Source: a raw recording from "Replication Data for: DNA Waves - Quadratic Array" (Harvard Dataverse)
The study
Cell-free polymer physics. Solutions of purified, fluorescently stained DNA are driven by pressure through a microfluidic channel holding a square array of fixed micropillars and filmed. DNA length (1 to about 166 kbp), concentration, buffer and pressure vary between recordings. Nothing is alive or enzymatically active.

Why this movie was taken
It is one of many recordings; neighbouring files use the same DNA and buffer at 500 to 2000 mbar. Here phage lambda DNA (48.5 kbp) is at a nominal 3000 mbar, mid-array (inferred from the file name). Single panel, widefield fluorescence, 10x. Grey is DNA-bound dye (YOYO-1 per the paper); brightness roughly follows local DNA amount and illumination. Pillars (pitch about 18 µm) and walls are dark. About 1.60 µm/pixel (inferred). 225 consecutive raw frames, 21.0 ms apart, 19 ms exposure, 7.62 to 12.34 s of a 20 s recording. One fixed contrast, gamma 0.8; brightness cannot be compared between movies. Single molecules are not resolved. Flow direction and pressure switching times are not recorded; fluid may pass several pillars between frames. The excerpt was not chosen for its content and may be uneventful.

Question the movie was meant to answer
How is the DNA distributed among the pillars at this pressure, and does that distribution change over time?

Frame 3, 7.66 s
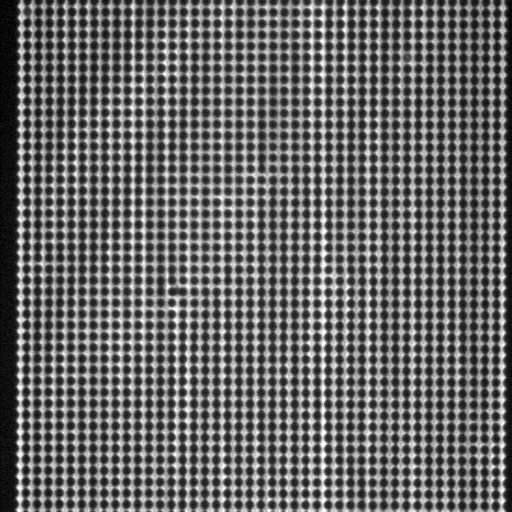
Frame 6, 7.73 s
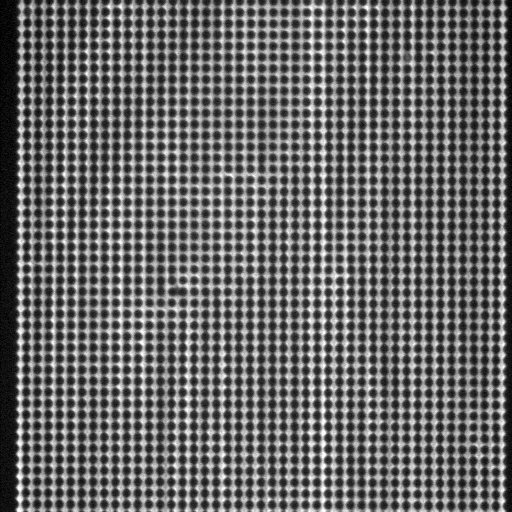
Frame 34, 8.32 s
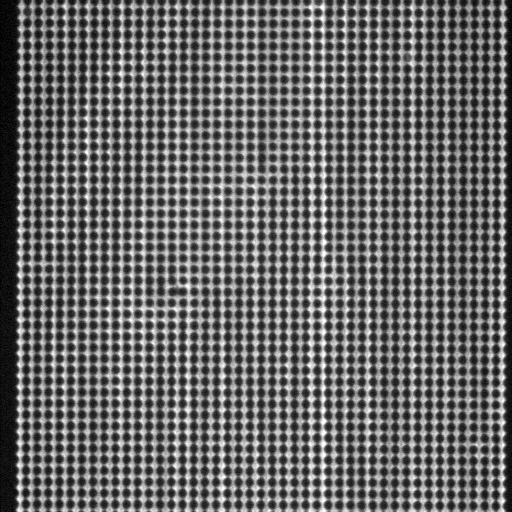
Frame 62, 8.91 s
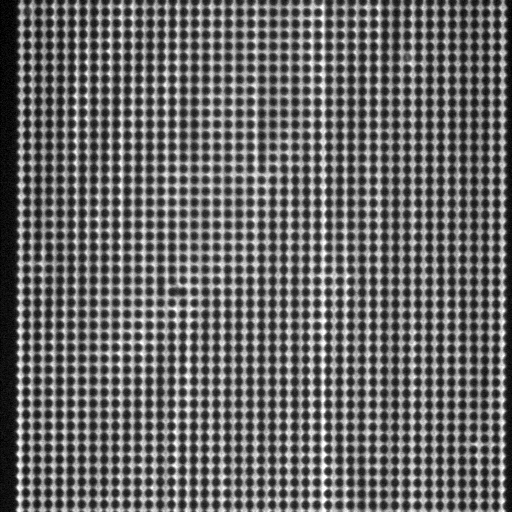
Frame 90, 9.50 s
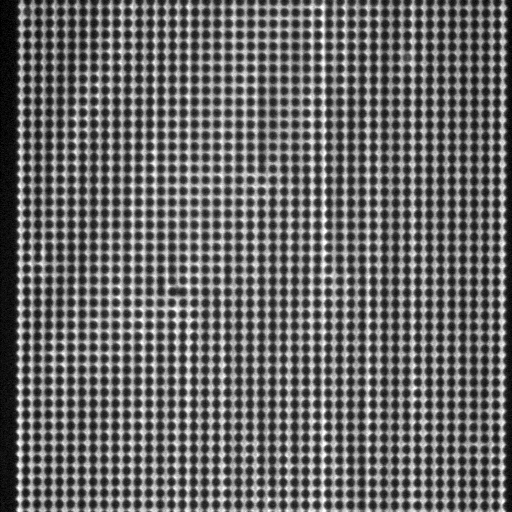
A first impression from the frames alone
Slow, narrow oblique bands of DNA-filled crosswise gaps cross a stream moving about seven times faster. Seen: bands of filled crosswise gaps, roughly ten columns long, repeatedly advance about 3 pillar rows per frame. DNA variation in the long lane and toward the far wall moves about 20 rows per frame. Each exposure lasts 19 of 21 ms, so a pattern carried at stream speed would smear over about 18 rows, yet single bands and stepped segments are much narrower. The background does not predict this at 50 ng/uL, probably only near overlap; published waves in square arrays were in more concentrated DNA. Inference: a travelling routing state, perhaps elastic, that DNA passes through. The 14-row spacing raises an aliasing worry (3 + 14 = 17 rows per frame, close to stream speed), but exposure blur would then nearly erase the train.

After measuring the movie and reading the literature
Slow DNA bands crossing a faster DNA stream
When dissolved DNA is pushed hard through a grid of tiny posts, slanted bands of DNA-filled shelters behind the posts move downstream about six times slower than the bright streaks in the open lanes beside them, which looks like a further case of the travelling DNA waves already described by the same group.

What cannot be tested comes first: there are no beads, no second frame rate and no Newtonian control, so cause and DNA passage through the bands are inferred.

Lambda DNA is pushed through a square pillar array at nominally 3000 mbar. Between in-line pillars lie sheltered crosswise gaps, usually dim. I fitted the lattice and followed every gap over 225 frames. Slanted bands of filled and emptied gaps are clear, strongest between the bridge and the left wall, and present in the upper right.

They are slow. Of 35 strictly isolated bright bands, 29 advance about 3 rows in one frame, against 23% in random frames; dark bands agree less well, 24 of 47 against 29%. Averaged along their length, bands step 2.9, 6.1, 9.7 and 13.0 rows over one to four frames. Lanes in the same window carry streaks at about 19 rows per frame. The ratio is about six. Only 18 of 33 overlapping windows show this motion.

Aliasing is unlikely. Isolated bands have no neighbour to be confused with, and lane streaks lengthen with pressure from 500 to 2000 mbar, as exposure blur demands, while crosswise-gap patterns stay about 3 rows long in all five movies. Lane streaks at 3000 mbar are shorter than at 2000, which blur alone does not predict; the slow component in lanes may explain it. The 14-row spacing is not supported. Raw frames are consecutive, and lattice sampling and averaging did not create the motion, since shuffled frames lose it.

Oblique bands occur in 3 of 4 other movies, none at 500 mbar above a limit between 10% and 20%. Their drift is below one row per frame: at one frame the best step is zero in all windows at 1000 and 1500 mbar. Those three movies probably show another field, with opposite tilt, so no speed law with pressure is claimed.

Filled gaps brighten by a third, lanes by 5%. This fits dead zones filling and washing out in sequence.

The phenomenon is known. The record concerns elastic DNA waves in quadratic arrays, and PMC10893274 and PMC10603618 describe oblique waves, mirrored tilts, thresholds, and accumulation and shedding in gaps. The source paper could not be opened. The surprise at 50 ng/uL is weak: 2.3 ug/mL T4 is given as about 0.15 C* in 0.9x TE, which by the stated scaling puts lambda near 40 ug/mL, and lower salt should lower it (inference).

Verdict: a real pattern, a new case of a known kind. What may remain new is the speed ratio, from one movie.

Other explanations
1) Aliasing of a train carried at stream speed: about 2%. Against: 29 of 35 strictly isolated bands step about 3 rows; crosswise-gap length stays 3 rows as lane streaks lengthen; simulated blur would leave 9-14% of a 14-row train's contrast or widen a single band to 15-17 rows; at 1000 mbar aliasing needs about 8-row spacing, where autocorrelation is -0.14. Not tested: another frame rate. 2) Wake DNA drifting slowly as material, not a passing state: about 14%. For: a -4 row component in lanes. Against: lanes beside it also carry -19 rows; but that lane component may be optical spill-over, since pillars brighten too. Cannot be separated without beads. 3) Effect of the bridge or pillar bending: about 3% as sole cause. Against: bands on the right side and in other movies; still possible as trigger. 4) Flicker, drift, splicing, noise: under 1%.

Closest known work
Nearest: PMC10893274 (opened in part): 400 ug/mL lambda DNA at about 4 C*, quadratic and other arrays; waves, dead-zone accumulation and shedding, shedding cascades downstream. Same phenomenon; differs in concentration and salt; no wave-to-stream speed ratio in the parts read. Left as possibly new: that ratio (about 1/6 in one movie). PMC10603618 (opened in part): same group, triangular pillars; oblique waves above a flow threshold, mirrored orientations for round pillars, wakes or vortices changing as waves pass; no speed ratio in the passages read. PMC9611613 (opened in part): T4 DNA in displacement arrays, waves at 23 ug/mL; gives C* values. PMC6368571 (opened in part): elastic waves between two obstacles; there waves outrun the flow (maximum Mach about 0.3), unlike here. PMC9852286 (abstract only): elastic waves in channel flow.

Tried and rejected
Whole-field H correlation at 1000-2000 mbar is dominated by a near-stationary peak. First isolated-band linking took the peak nearest to -3 and was biased; replaced by a symmetric search with strict isolation and a random-frame null (a check stopped on an error after the bright lag-1 result and lag-2 mean). A gain limit of 1.5 left no windows at 1000-1500 mbar; 1.2 was used with a 500 mbar injection test. The injected band was set to 0.8 rows/frame and recovered at 0.87-0.98, so sub-row speeds may be read about 10-20% high. Literature searches for low-salt overlap and wave speed gave no direct match in titles and openings.

